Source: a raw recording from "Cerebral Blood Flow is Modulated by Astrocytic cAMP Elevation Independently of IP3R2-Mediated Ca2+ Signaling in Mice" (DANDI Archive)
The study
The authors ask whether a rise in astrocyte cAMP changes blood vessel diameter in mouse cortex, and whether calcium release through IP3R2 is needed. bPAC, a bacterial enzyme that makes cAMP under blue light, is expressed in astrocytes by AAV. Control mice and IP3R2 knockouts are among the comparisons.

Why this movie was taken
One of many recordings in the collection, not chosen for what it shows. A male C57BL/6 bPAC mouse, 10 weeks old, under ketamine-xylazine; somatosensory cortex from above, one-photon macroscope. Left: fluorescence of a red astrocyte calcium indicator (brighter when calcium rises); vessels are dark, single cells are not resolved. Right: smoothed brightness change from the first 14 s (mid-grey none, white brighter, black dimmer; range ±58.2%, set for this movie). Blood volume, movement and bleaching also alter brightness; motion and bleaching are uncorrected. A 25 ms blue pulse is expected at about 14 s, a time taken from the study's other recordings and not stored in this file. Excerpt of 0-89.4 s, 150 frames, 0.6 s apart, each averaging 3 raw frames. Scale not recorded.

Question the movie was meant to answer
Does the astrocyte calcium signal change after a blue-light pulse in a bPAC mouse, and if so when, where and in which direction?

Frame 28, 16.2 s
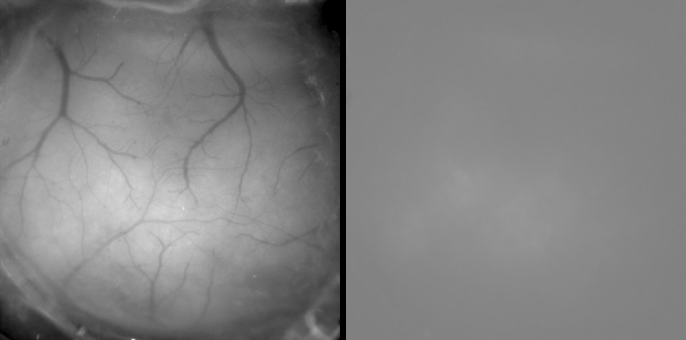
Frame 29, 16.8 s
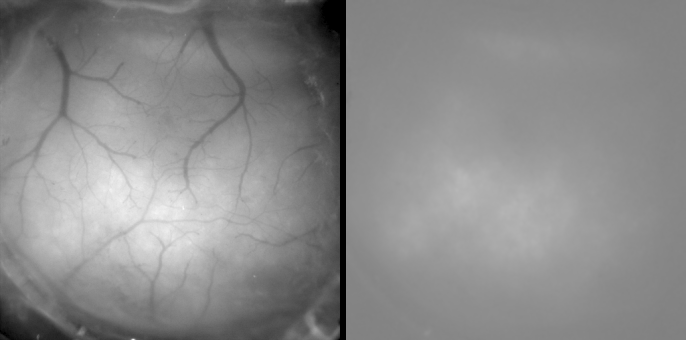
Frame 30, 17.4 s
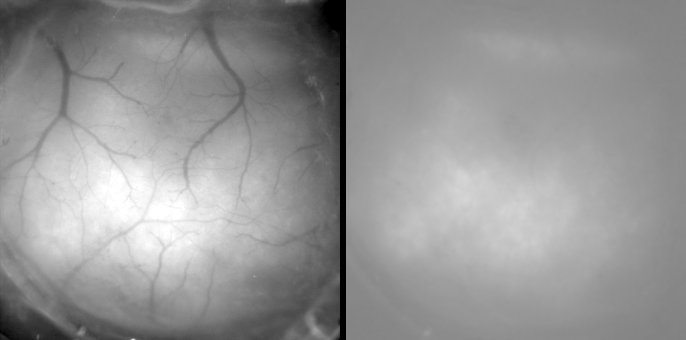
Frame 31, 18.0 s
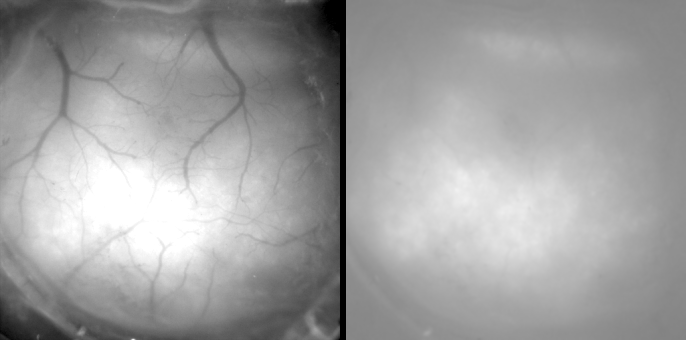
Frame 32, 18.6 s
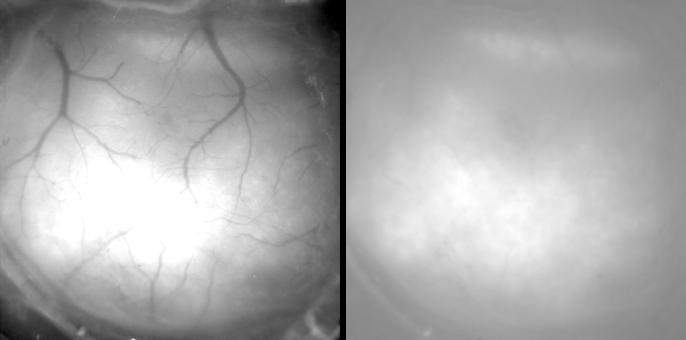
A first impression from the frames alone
One brief pulse is followed by a large astrocyte calcium rise, delayed by one to two seconds and building in place with no front. Frames: the map is flat to 15.0 s, lifts at 15.6 s, is near 10% at 16.2 s and over 50% in the core by 18.6 s. Most cortex crests at 20.4-21.0 s. The same patches lead throughout. Knowledge: astrocyte calcium is usually credited to Gq and IP3, not to cAMP. Inference: cAMP made in parallel in many cells engages a self-amplifying calcium release, since the delay and accelerating onset argue against direct photoactivation of the indicator. As the notes record, two control mice show no rise and other bPAC recordings rise. The pulse time is assumed and IP3R2 is untested.

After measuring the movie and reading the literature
Delayed astrocyte calcium surge in light-driven cAMP mice
In all four recordings from three mice whose cortical astrocytes carry a light-driven cAMP enzyme, a red calcium signal rises for several seconds starting one to three seconds after the expected blue flash, and in two comparison mice it does not.

What cannot be tested here comes first. The blue pulse is not logged, no IP3R2 knockout, cAMP readout or blocker is among the movies, and nothing proves that the control mice had a working indicator or received light. What follows is a seen response with an inferred cause.

The response is real. The astrocyte signal is flat to 15.0 s, then the core reads 1.6, 7.4, 17.5 and 29% in successive 0.6 s frames and peaks near 56% at 20.4 s, where the map is partly clipped. Onset is far above noise (z = 8, 29, 66 from frame 27), motion is at most 0.05 px, and the left panel gives the same timing with saturated pixels removed, so smoothing, averaging and display scaling did not make it.

It appears in 4 of 4 bPAC recordings from 3 mice (41, 28, 10.5 and 6.7%) and in 0 of 2 control mice. Fitting the weakest bPAC response to the controls gives 0.11 +/- 0.09% and -0.02 +/- 0.04%. Controls differ in sex and age.

'Building in place' is nearly right. Onset and near-peak maps have the same shape (r at least 0.95). The core leads slightly: 0.9 s when clipped blocks and rim are counted, about 0.5 s, under one frame, when they are not. Stronger sites are earlier in 4 of 4 recordings, weakly in movie 28. Graded drive explains this without a wave; that is inference.

The interpretation is half supported. Photoswitching of red indicators is a known fault, but it should appear with the pulse; no early step is seen. A bPAC-dependent calcium rise is the best reading, about 75%. Self-amplifying release is not shown: any multi-step cascade gives an accelerating onset, and responses grade from 7 to 41% at tissue scale.

Nor is it surprising. It is the study's own assay. The source paper, PMC12260423, could not be opened but very probably plots it. The nearest paper opened shows forskolin raising calcium in over 95% of cultured astrocytes; what is left is the in vivo, single-pulse timing. A Gq opsin in living cortex gives similar delays, shorter with stronger light. Against a simple rule, olfactory-bulb astrocytes are reported to lack beta-receptor calcium transients.

A link between size and latency is only a lead: three mice, an assumed pulse time, non-monotonic 10% times in movie 20, and two recordings of one mouse that differ. A logged trigger, IP3R2 knockouts, and sex-matched indicator-only mice shown to respond to another stimulus would decide.

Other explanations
1. Direct photoswitching of an mApple-type red indicator (known for jRGECO1a and RCaMP3). For: the indicator is not named. Against: it should appear with the pulse and relax; here the rise starts late and lasts 5-8 s, and controls show no step. About 4%, conditional on controls carrying the indicator and receiving light.
2. Arousal or noradrenaline from seeing the flash (same laboratory: LED alone dilated vessels in awake controls). Against: anaesthesia, 2 of 2 controls flat, response centred on one patch. About 3%.
3. Control failure (weak indicator, no light, sex or age). Control brightness (6722 and 5085 units) overlaps bPAC mice (4802-8643), but autofluorescence is not separated. This removes specificity, not the rise. About 12%.
4. Probe sensitivity to cAMP or pH (Pink Flamindo responds to bPAC). Against: metadata name a calcium indicator. The return to baseline by 30 s is not decisive, since cAMP after a brief flash can fall within seconds (PACmn). About 6%.
5. Blood volume, motion, focus: shift at most 0.05 px; dilation should darken; +56% is too large. About 1% for the rise; may add to the later -8%.
6. Cell-to-cell spread from the core: for, the core leads slightly; against, early and late maps match (r at least 0.95) and unclipped lag is only about 0.5 s. About 4%.
7. cAMP acting through neurons or released transmitter, then astrocyte receptors: not excluded, about 15% (overlaps the main explanation).

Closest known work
Nearest opened: PMC10706453. Forskolin raises Fura-2 calcium in more than 95% of cultured astrocytes; the authors propose PKA acting on IP3-sensitive stores. Same: cAMP-raising stimulus, then astrocyte calcium. Differs: culture, drug, no timed pulse. Left as new relative to it: in vivo cortex, one brief pulse, seconds-scale timing; this is probably in the source paper.
PMC12260423 (source; tried, not available).
PMC8019746 (opened): Opto-alpha1AR in cortical astrocytes in vivo; 1 s blue pulse, calcium onset 2.76 s (strong) or 5.71 s (weak), rise 4.9 s. Same: light-dependent latency. Differs: Gq receptor, longer decay.
PMC10487464 (opened): same laboratory, Gq opsin, calcium and vessels.
PMC12554215 (opened): DdPAC in cortical astrocytes; raises blood flow, and synaptic potentiation persists in IP3R2 knockouts and with CalEx; passages read report no astrocyte calcium response.
PMC13355343 (opened): olfactory-bulb astrocytes, mostly calcium driving cAMP; cites no beta-receptor calcium transients, which cuts against a simple cAMP-to-calcium rule.
PMC5544736 (opened): bPAC with red cAMP sensor in HeLa cells.
PMC8522238 (opened): bPAC/PACmn cAMP kinetics.
PMC13167472 (opened): photoswitching of red indicators.

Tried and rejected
Measurements against my reading: (a) with clipped blocks and rim removed the core-to-edge lag falls from 0.9 to about 0.5 s; (b) in movie 20 the 10% time by amplitude fifth is not monotonic (16.62, 16.73, 16.74, 16.77, 16.49 s), and the amplitude-latency link in movie 28 is weak; (c) same-mouse recordings differ, 41 against 28% and 17.5 against 18.0 s, so session or trigger matters as well as expression; (d) control 11 left +0.75% after a straight-line bleaching fit, which a quadratic baseline with a response template reduces to 0.11 +/- 0.09%.
Also tried: LED flash search, no step at 13.2-15.0 s in any bPAC movie. Plane-wave fit explains 7% of half-rise variance in the main movie, 10% in 22, 21% in 20, and 41% in 28, where a slight directional trend exists. Vessel width: left 7.66 px before, 7.84 px at peak; right 12.36 and 12.25 px; confounded by tissue brightness. Ten searches used; none returned the source paper or an astrocyte bPAC calcium paper.

